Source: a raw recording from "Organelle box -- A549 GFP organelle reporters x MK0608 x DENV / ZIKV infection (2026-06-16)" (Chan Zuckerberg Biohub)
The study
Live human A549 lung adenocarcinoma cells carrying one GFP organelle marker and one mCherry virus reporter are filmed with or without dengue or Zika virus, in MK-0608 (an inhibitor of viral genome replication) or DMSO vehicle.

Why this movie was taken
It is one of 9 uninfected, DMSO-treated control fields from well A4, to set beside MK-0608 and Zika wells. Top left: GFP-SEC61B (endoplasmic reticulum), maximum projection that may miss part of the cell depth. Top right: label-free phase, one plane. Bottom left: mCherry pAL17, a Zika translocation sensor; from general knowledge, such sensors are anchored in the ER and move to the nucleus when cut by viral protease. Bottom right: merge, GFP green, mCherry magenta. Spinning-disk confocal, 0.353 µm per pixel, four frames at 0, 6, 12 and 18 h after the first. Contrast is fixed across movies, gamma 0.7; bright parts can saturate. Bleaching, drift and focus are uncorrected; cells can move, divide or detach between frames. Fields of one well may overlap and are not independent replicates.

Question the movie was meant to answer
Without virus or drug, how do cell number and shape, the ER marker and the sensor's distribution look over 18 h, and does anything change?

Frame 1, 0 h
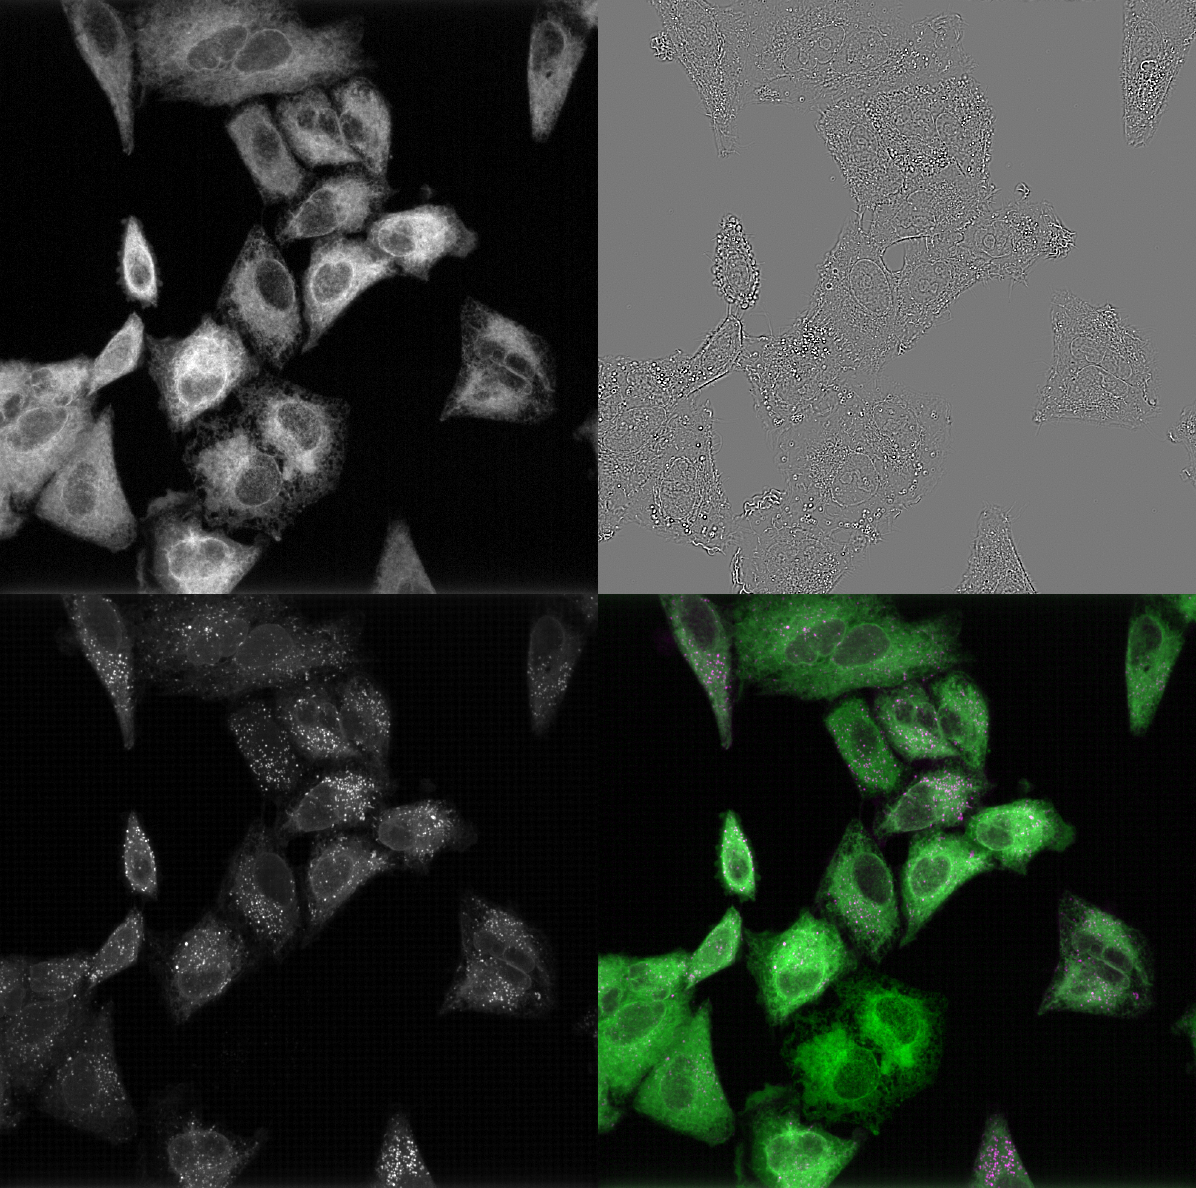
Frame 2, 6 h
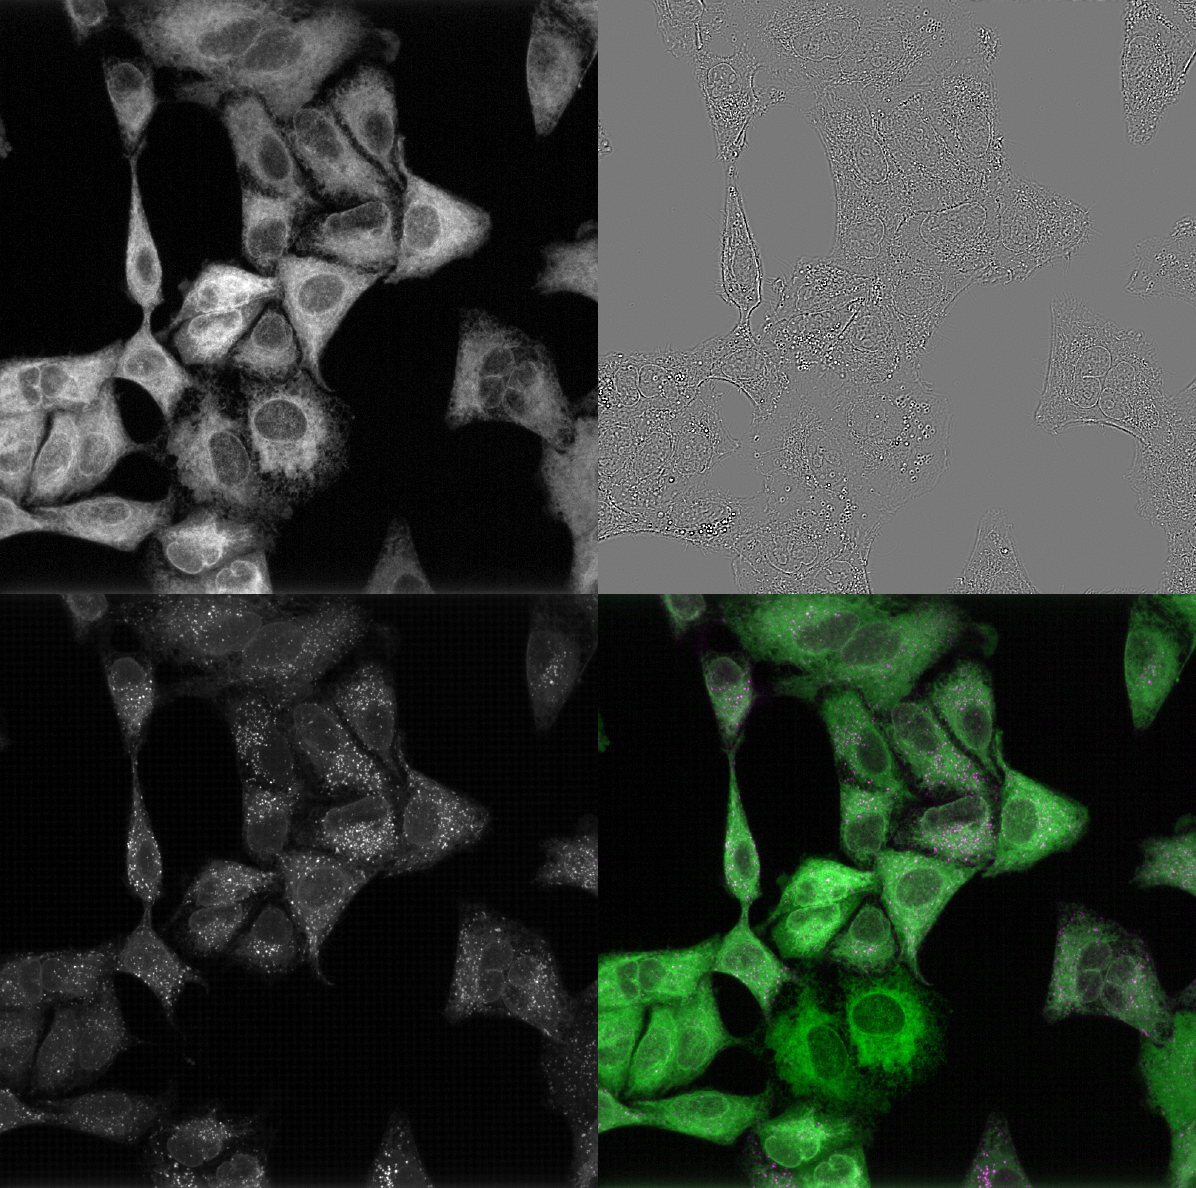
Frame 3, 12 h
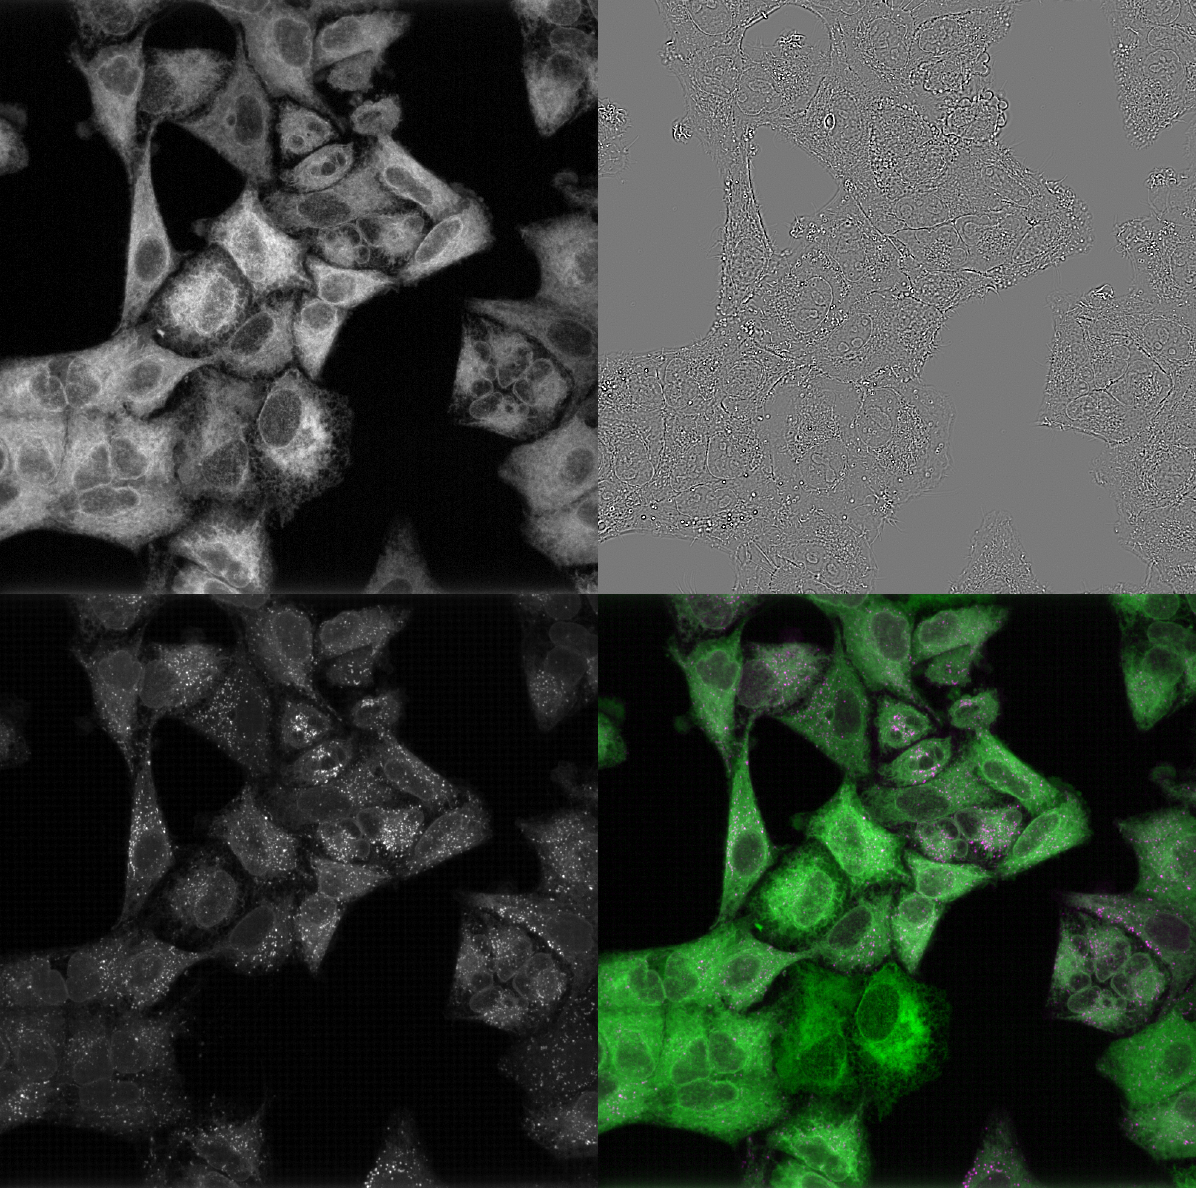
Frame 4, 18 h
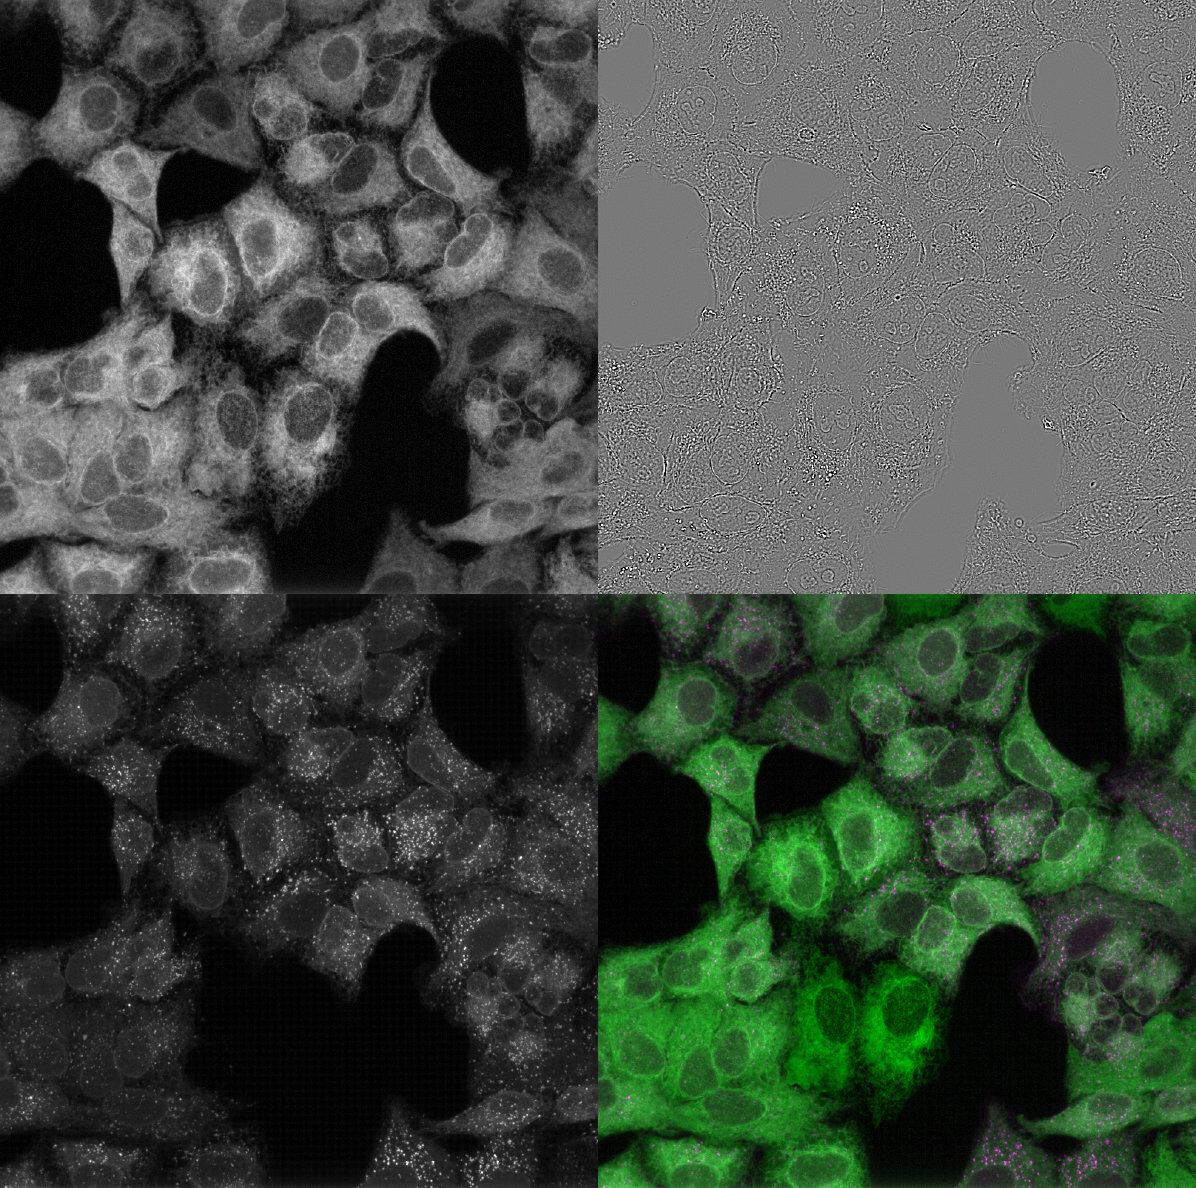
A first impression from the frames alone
Abnormal nuclei gather around a shared centre and become more numerous in a persisting rosette of probable sisters. SEC61B lines a few nuclear profiles pressed against a shared border at 0 and 6 h. More profiles lie in four ER masses at 12 h, and a ring of small profiles remains at 18 h. The profiles stay at the cells' common centre while dense ER lies outside. Known: missegregated chromosomes form micronuclei, and sister nuclei can stay close if abscission is delayed. Guess: a family dividing with repeated missegregation or incomplete abscission, with nuclei held toward old division sites or shared junctions. One repeatedly lobulating syncytium is less likely because phase shows borders.

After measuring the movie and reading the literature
Two odd-nucleus cells become four, nuclei huddled inward
In one group of untreated lung-cancer cells, two neighbours with misshapen nuclei most likely each divided once, giving four cells whose lobed or multiple nuclei crowd toward their common meeting point; pairs with similar nuclei were seen in four of five other films, but no second four-cell group was followed.

What cannot be tested comes first. No mitosis was filmed and no DNA, lamin or midbody label exists, so division and descent are inferred, and missegregation or delayed abscission as a cause is untested.

What is seen is one group in an uninfected, vehicle-treated field. At 0 h two cells lie together with nuclei flattened along the shared border. At 6 h there are two cells with two nuclear profiles each and dense ER on the far side. At 12 h four ER masses surround about nine profiles, with phase lines meeting between them. At 18 h four masses and about eight profiles remain.

By hand outlines, nuclear area per cell falls from about 160 to 88-106 µm² and mean cell area from 568 to 280 µm² between 6 and 12 h, while group totals barely change. Two divisions, one by each of the two cells, is the simplest reading. The increase in profiles is a single step. At 12 h the four ER masses have a sensor-to-ER ratio of 0.43-0.48, shared by 1 of 18 other patches, which favours common descent. Three measurements weaken this: GFP level alone is not distinctive, the two cells differ in brightness at 0 h, and one cell's ratio departs at 18 h, perhaps through its outline.

Nuclei lie nearer the centre than ER in 12 of 12 cell-frames, a comparison partly built into the masks; the shift points more than 50° away from the centre in 3 of 12. The GFP projection could split or overlap lobes, so profiles are not a count of nuclei. Phase, a separate single plane, shows the main borders and several rims, so the group itself is not a projection product.

Pairs with lobed nuclei against a shared border occur in 4 of 5 other movies, including one MK-0608 field, but no second persistent four-cell rosette was followed. In three places followed, the pattern loosened, changed partners or rounded up; nuclei became rounder in two, and in the third one cell stayed multi-lobed. Some lobulation may thus be the passing nuclear shape of recently divided cells. The parents' two-profile nuclei at 6 h keep inherited abnormality plausible, and repeated micronucleation across divisions is already in print (PMC6505630; PMC6051344).

The syncytium is unlikely but not excluded, since phase lines are incomplete. The record has no paper and does not mention this. What remains new is one A549 example of a spatial arrangement without a mechanism. The deciding experiment is DNA, lamin and midbody labels imaged every few minutes.

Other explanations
1. Transient post-mitotic lobulation, not micronuclei, for most extra profiles: about 45%; compatible with the main account. For: of 3 places followed elsewhere, nuclei are rounder later in 2 (A4_2, B4_2). Against: in the third (A4_0) one cell stays multi-lobed; here profiles persist from 12 to 18 h and the parents were two-profile at 6 h. Cell identity across frames is inferred in all 3.
2. Two binucleate cells cleaving late, without mitosis: about 10%. For: 4 profiles then 4 cells; summed nuclear area rises only from 322 to 378. Against: profiles rise to about 9; ER looks continuous across each 6 h cell.
3. Unrelated cells arriving: about 7%. Against: position and ratio; the 18 h outlier ratio weakens this.
4. One lobulating syncytium: about 5%. Against: phase lines; but they are incomplete and no continuity test exists.
5. Projection or display artefact as the sole cause: about 2%.
Separate question: nuclei held by an old midbody or bridge, about 7%. None is resolved; ordinary off-centring toward contacts suffices.

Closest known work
Nearest opened: PMC6505630 (passages). Micronucleated PtK1 cells often missegregate at the next division; micronuclei formed again in one or both daughters in 41.5% of cases, and cytokinesis sometimes failed. Same: abnormal nuclei passing through division. Differs: PtK1 cells, DNA followed, no rosette, no ER label. Left as new: only one A549 four-cell example of the spatial arrangement, without a mechanism.
- PMC6051344 (opened): 71% of divisions kept micronuclear chromatids as micronuclei, RPE-1 p53 knockdown. DNA tracked; no arrangement studied.
- PMC8035210 (opened): multinucleated RPE1 cells arrest in G1. A contrast only if our cells are truly multinucleate, which is untested.
- PMC9066052 (opened): same ER marker; ER-ensheathed misaligned chromosomes give micronuclei; errors induced.
- PMC2669054 (opened): sarcoma cells multinucleate mostly by failed cytokinesis.
Nuclei off-centre toward cell contacts (Dupin 2009, Burute 2017) are leads from memory, not opened: guessed ids not in the collection, not found by searches.

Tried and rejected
- Arrangement unique to this group: rejected; ordinary pairs show it.
- Continuing fragmentation: not supported; about 9 then 8 profiles at 12 and 18 h.
- First reporter test included two background-like patches; repeated without them. GFP alone was not discriminating.
- Frequency of lobed or multi-profile nuclei, roughly one cell in five at 0 h in A4, was an unblinded impression and is not used as a rate.
- A check failed and gave no result; repeated as a check.
- Not run: mitosis, DNA content, midbody, cytoplasmic continuity; impossible with these data.

